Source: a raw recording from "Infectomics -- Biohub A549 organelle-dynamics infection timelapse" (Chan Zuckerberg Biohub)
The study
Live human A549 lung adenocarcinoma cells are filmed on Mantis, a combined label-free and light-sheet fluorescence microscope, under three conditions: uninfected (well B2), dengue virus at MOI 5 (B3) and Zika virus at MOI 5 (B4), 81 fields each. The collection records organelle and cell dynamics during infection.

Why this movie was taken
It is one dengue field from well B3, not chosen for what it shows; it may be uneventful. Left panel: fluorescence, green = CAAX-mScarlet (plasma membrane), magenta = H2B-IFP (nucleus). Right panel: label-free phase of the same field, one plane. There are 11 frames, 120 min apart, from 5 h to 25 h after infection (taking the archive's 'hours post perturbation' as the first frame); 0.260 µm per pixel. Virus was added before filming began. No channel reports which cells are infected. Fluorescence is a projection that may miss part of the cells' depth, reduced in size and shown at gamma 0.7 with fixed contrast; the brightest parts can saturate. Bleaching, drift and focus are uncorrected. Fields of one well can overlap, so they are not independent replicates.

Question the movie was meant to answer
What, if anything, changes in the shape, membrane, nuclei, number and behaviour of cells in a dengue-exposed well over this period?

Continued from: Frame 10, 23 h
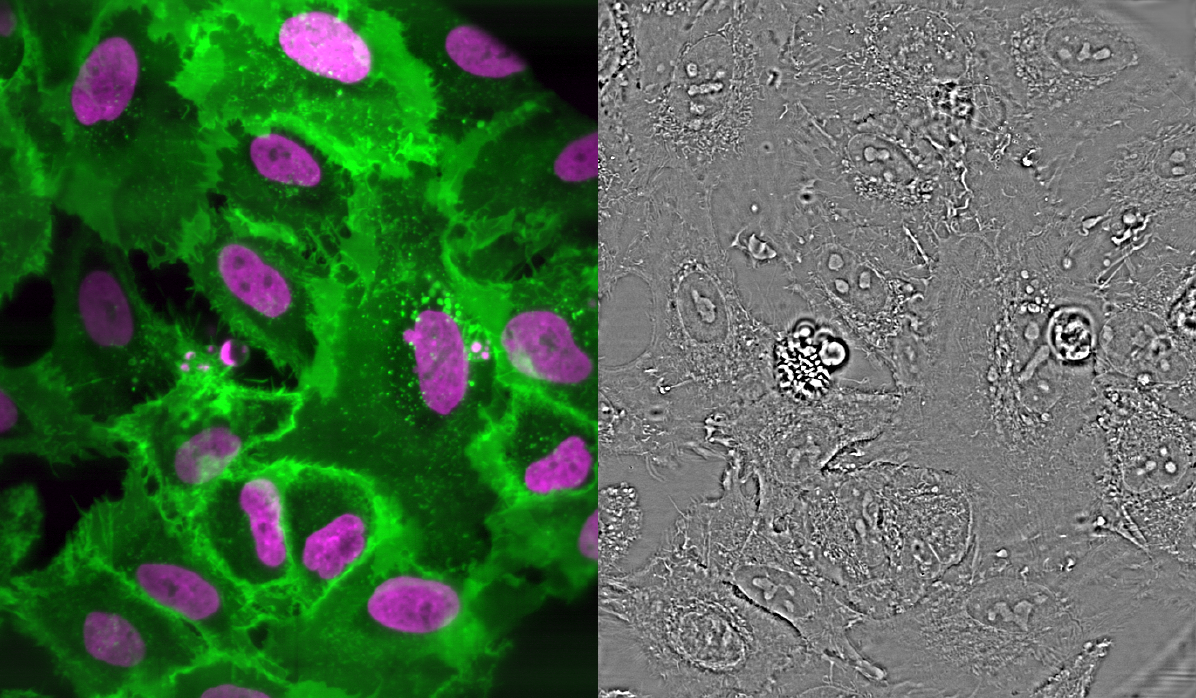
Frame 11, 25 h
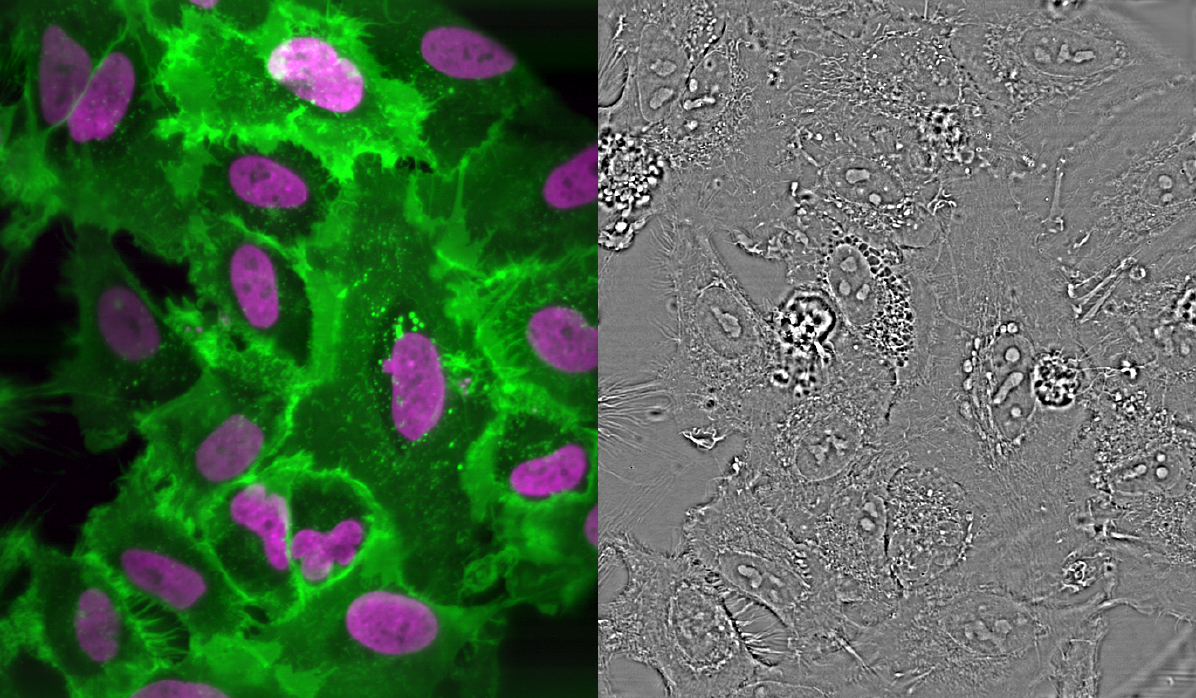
Neighbouring cells have largely resealed the site of the apoptotic death. CAAX-rich ruffles now cover most of the bare patch, and the corpse's H2B balls have faded to faint specks, although a refractile mass persists. The remains are probably being degraded, or have risen beyond the fluorescence depth. Beside the large nucleus the older corpse's H2B has dimmed too, but it was as faint at 21 h, so depth rather than digestion may explain it. A large blebbed, refractile mass now lies at the left edge, probably another dying cell, though it may have moved in.

The cell just above the fresh corpse has filled with low-index, phase-dark vacuoles within two hours, yet keeps a smooth nucleus and nucleoli. Fluid uptake, phagocytic or lysosomal swelling, or dilated ER could explain this. In other work, Zika virus triggers ER-derived vacuolation before paraptosis-like death (PMC6971992), but one unmarked cell cannot show it here.

The paired daughters' nuclei have become strongly lobed without general condensation. Daughters in uninfected fields can also have lobed nuclei, so this need not be viral or apoptotic. At the left edge, a cell has withdrawn, leaving retraction fibres.

By 25 h most cells remain spread with intact nuclei. Death and vacuolation are at their height, but a dengue cause remains unproven.

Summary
A549 cells behave here as a motile, proliferating epithelial sheet. Probably actin-driven ruffles and adhesion turnover let them crawl, make and break contacts, and reseal gaps. At 5 h they form a sparse, flat island. They loosen and ruffle at 7 h, then spread and close gaps from 9 to 17 h, with stretched processes retracting (15 to 17 h). Nuclei yield to crowding: the large cell's nucleus is bent at 11 h, nearly bilobed at 13 h and elongated again at 15 h.

Two cells probably divided: one was a rounded pair at 7 h and two flat daughters by 9 h, the other divided between 17 and 19 h. Death shows mainly later. An apoptotic mass appeared at 19 h, another cell rounded up by 21 h and left no daughters, the spread cell beside the large one became apoptotic between 21 and 23 h, and a further blebbed mass lay at the field edge at 25 h. Neighbours largely resealed these sites. At 25 h one cell is vacuolated, yet most cells remain spread with intact nuclei and nucleoli.

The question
The movie answers partly. Shape and contacts change throughout, nuclear deformation is mostly reversible (11 to 15 h), and death and vacuolation cluster late (19 to 25 h). Refractile remains at 7 to 9 h mean that death was not exclusively late. Nuclei rise from about 11 to about 19; two divisions explain little of this, so most came from cells crawling in. Substrate-bound debris stays put through 11 h, so early shifts are migration, not stage drift.

Three uninfected fields also crawl, divide and gain nuclei, so those behaviours are not dengue effects. Late blebbed masses differ: at 25 h they are few in the uninfected fields and more extensive in this and two other dengue fields, which may overlap. Another dengue field has a similarly vacuolated cell, and I saw none in the uninfected late frames examined. This fits a virus-associated rise in death, but rests on one well per condition and no infection marker. One study of A549 at the same MOI found all cells infected yet little death or shape change at 28 h (PMC3966871), so well differences or imaging stress must be excluded. No synchronous cytopathic effect is visible.

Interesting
First, the large cell's nucleus folded around a CAAX-rich vesicle cluster and recovered within about four hours. This could mean centrosomal or organelle pressure on a soft lamina. The deformation is clear; its cause is a guess. Centrosome and lamin A/C labels, with dynein or myosin inhibition, would test it.

Second, the cell bordering the fresh corpse filled with phase-dark vacuoles by 25 h while its nucleus stayed smooth. Engulfment, macropinocytosis or flavivirus-linked ER dilation are possible. Vacuolation is clear; its origin is unknown. Dextran uptake, LAMP1 and ER markers, plus dengue NS3 or dsRNA staining, and counts across all B2 and B3 fields would distinguish these.

Third, the later daughters, compact at 19 h, had irregular nuclei at 21 h and strongly lobed ones at 25 h. Two pairs of uninfected daughters also had irregular or lobed nuclei within about four hours of division, so dengue is not needed; defective segregation or confinement could exaggerate it. Imaging every five minutes, with lamin staining and lobing rates in B2, would test it.

